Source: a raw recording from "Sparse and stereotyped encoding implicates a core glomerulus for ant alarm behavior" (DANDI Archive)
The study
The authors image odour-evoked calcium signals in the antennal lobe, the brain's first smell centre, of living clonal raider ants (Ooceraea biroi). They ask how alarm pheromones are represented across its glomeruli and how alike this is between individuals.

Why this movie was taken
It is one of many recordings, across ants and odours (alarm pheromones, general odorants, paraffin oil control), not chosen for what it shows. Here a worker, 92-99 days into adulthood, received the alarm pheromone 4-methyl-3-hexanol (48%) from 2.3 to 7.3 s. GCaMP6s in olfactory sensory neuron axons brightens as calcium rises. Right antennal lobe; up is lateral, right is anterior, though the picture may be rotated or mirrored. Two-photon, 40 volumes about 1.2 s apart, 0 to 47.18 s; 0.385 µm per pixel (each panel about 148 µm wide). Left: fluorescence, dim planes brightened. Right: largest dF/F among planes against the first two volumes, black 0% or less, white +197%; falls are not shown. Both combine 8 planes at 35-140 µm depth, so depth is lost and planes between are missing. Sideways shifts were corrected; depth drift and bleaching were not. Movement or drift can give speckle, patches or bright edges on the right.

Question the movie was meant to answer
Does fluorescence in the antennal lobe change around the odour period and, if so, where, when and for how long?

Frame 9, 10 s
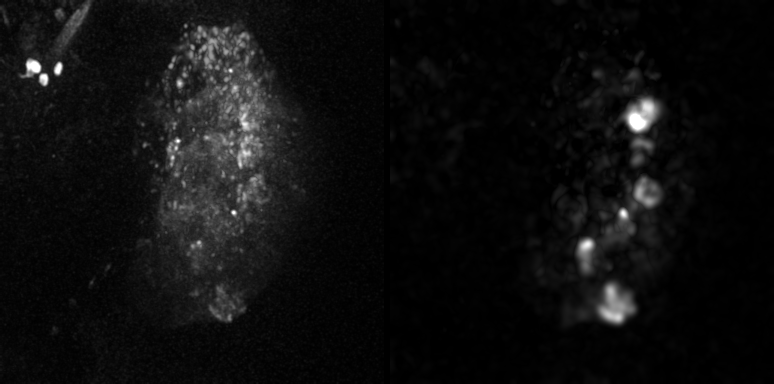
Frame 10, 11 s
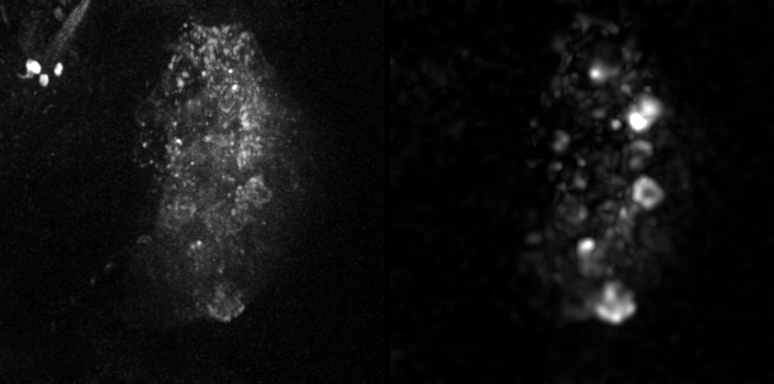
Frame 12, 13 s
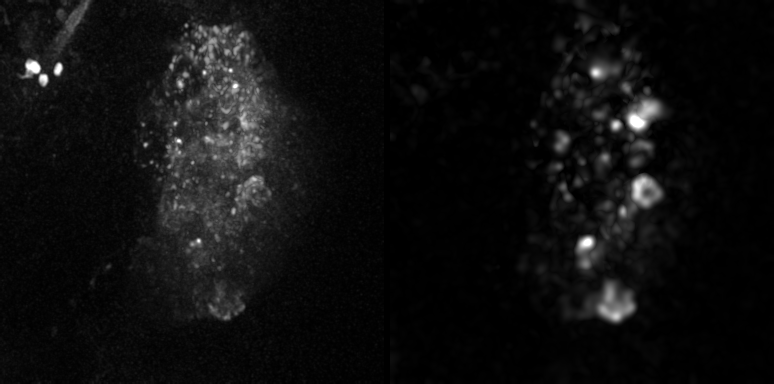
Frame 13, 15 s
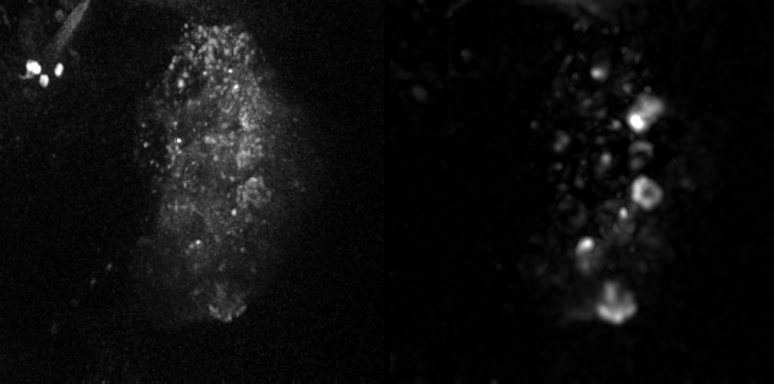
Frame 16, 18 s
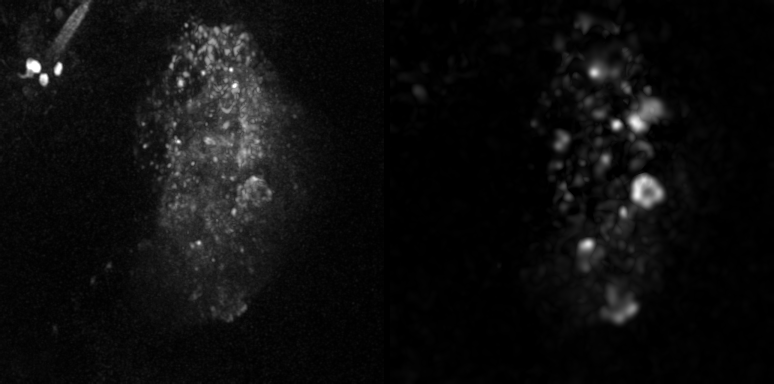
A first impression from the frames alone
Two glomeruli driven by the same pheromone pulse have very different time courses. Seen: the lateral-anterior site is near its maximum by 8-10 s, eases from about 13 s and is at about half by 22 s. The mid-lobe ring appears one volume later, fills in until 11 s, stays near its maximum to about 21 s and is still visible at 40-42 s. Known: GCaMP6s decay takes about a second or more, and both sites carry the same indicator, so indicator kinetics alone cannot make them differ. Inference: the two receptor types may differ in affinity or deactivation, in sensitivity to a falling odour tail, or in presynaptic inhibition of their terminals. Such a difference could carry both 'danger now' and 'danger recently' signals. Depth shifts distort the curves, but the order also holds in the calmer volumes at 8, 10, 15 and 17 s.

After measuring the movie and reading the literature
One alarm-smell glomerulus lags, in one ant
In both trials we measured from one ant, an alarm scent lit up one spot of the brain's smell centre about two seconds before another spot, which also faded to half later; the two then died away at similar rates, and a second ant showed the opposite order of onset.

The claim holds in 2 of 2 hexanol trials of one ant and fails in the one other ant that could be compared; it is not a rule for this species. The tests that would settle it, per-plane traces with axial registration and an odour measurement, cannot be run on projections.

In the main movie the lateral-anterior site rises to half by 7.1 s and peaks near 10 s; the mid-lobe ring rises to half at 9.2 s and peaks near 18 s. Half-falls are 21 and 30 s. The onset lag is the firmer part: it is 1.8 s in each of the ant's two trials when only the early maximum is used, but 1.6 and 1.0 s at a 20% threshold. With volumes 1.2 s apart and planes read in turn, up to about 0.8 s could reflect depth alone (inference).

Persistence is weaker. The ring's late shoulder dips and recovers with whole-lobe speckle, a sign of axial movement. The fall gap shrinks from 9 to 3 s in the repeat. With calm volumes only it vanishes in the main movie, where few exist, and is 3.6 s in the repeat; regression keeps it. The late decays are not distinguishable, about 14-16 s at both sites in both trials. In the repeat the lateral site is the brighter one at the end. The ring is later and broader, not longer in memory.

Cause is untested. With 4-methyl-3-heptanone the same ant's lateral site is nearly silent and the ring starts earlier, which suggests that timing depends on odorant and receptor. But relative to a neighbouring glomerulus the ring's lag is 2.7 s in one hexanol trial and 0.6 s in the other, against 1.1 s for the ketone, so this support is inconsistent. In the second ant the presumed ring rises 1.0 s before the lateral site and both fall at 21.8 s; homology there rests on position and shape.

Tuning suggests that the lateral site is the published 'alcohol' glomerulus PGa and the ring the 'broad' PGb (inference). The source paper could not be opened. Its sister paper plots time series of both and reports slower decline of PGb responses to 3-hexanone in older ants. The nearest work opened shows fast and slow responses set by neuron and odorant in Drosophila; only the single-ant example is left as new.

I conclude that a real onset difference exists in this ant, most likely ordinary response kinetics with movement enlarging the tail. 'Danger now' and 'danger recently' channels are unsupported; lateral inhibition and conversion of alcohol to ketone are untested and disfavoured.

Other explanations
1. Axial motion: about 75% that it contributes to the main-movie fall gap, under 10% that it makes the rise lag. For: speckle slope 2.5-3.1, dip at 14.5-16 s, smaller gap in the repeat, calm-only tie. Against: rise lag unchanged when the late shoulder is ignored.
2. Volume scanning: planes are read one after another, so sites at different depth are sampled at different moments. The displayed planes span 105 of about 160 µm, so up to about 0.8 s of a fixed lag could come from this (inference). About 25% that it makes a sizeable part of the 1.0-1.6 s threshold lag; it would repeat within an ant. It cannot give a 3-9 s fall gap.
3. Presynaptic lateral inhibition by the LA-driven network (about 10%). For: ring earlier when LA is silent; GABA shapes fly OSN terminals (PMC4994068, abstract). Against: no lag in the other ant although LA is strong; arc comparison inconsistent.
4. Low affinity of the ring receptor alone (about 8%): it should start late and stop early; the ring starts late and stops late (inference). No dose series available.
5. Secondary ligand: alcohol converted to ketone, or ketone impurity (about 5%).
6. LA holds two glomeruli merged by projection: likely, but both lobes rise before the ring (6.9, 7.6 vs 9.1 s).
7. Display clipping (about 3%): LAb gives the same order.

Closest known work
Nearest, opened in passages: PMC5696509. Drosophila OSN calcium responses are fast or slow depending on the neuron-odorant combination, with photoionisation controls. Same principle; differs in species and 1 s pulses. Left as new: only an example in one ant of a lag between two alarm-responsive glomeruli with similar late tau.
PMC11265976 (opened, passages): same ant and method; PGb responses to 3-hexanone decline more slowly in old ants; PGa and PGb time series plotted. No lag between glomeruli for hexanol in the passages read.
PMC5960692 (opened, passages): fly ORN axons show on, off and prolonged glomerular responses; post-odour patterns neither odour-specific nor reproducible, against a memory reading.
PMC13684750 (opened, passages): mouse nasal metabolism delays responses in metabolite-tuned glomeruli by about 50-200 ms; the ant lag is 1-2 s and no metabolism is shown.
PMC4994068 (not opened, abstract only): presynaptic GABA and temporal contrast in fly OSN terminals.

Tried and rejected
Rejected: clipping of LA (LAb); a single bright edge (sectors) and the late shoulder (early-maximum and threshold onsets) as causes of the rise lag; bleaching (left panel). Not found: a slower exponential tail in the ring. Came out against: second ant reversed; calm-only fall tie in the main movie; ring-arc lag inconsistent across hexanol trials. Could not be run: per-plane traces, axial registration and within-volume timing (only projections available); odour measurement; dose series; GABA block; more ants.

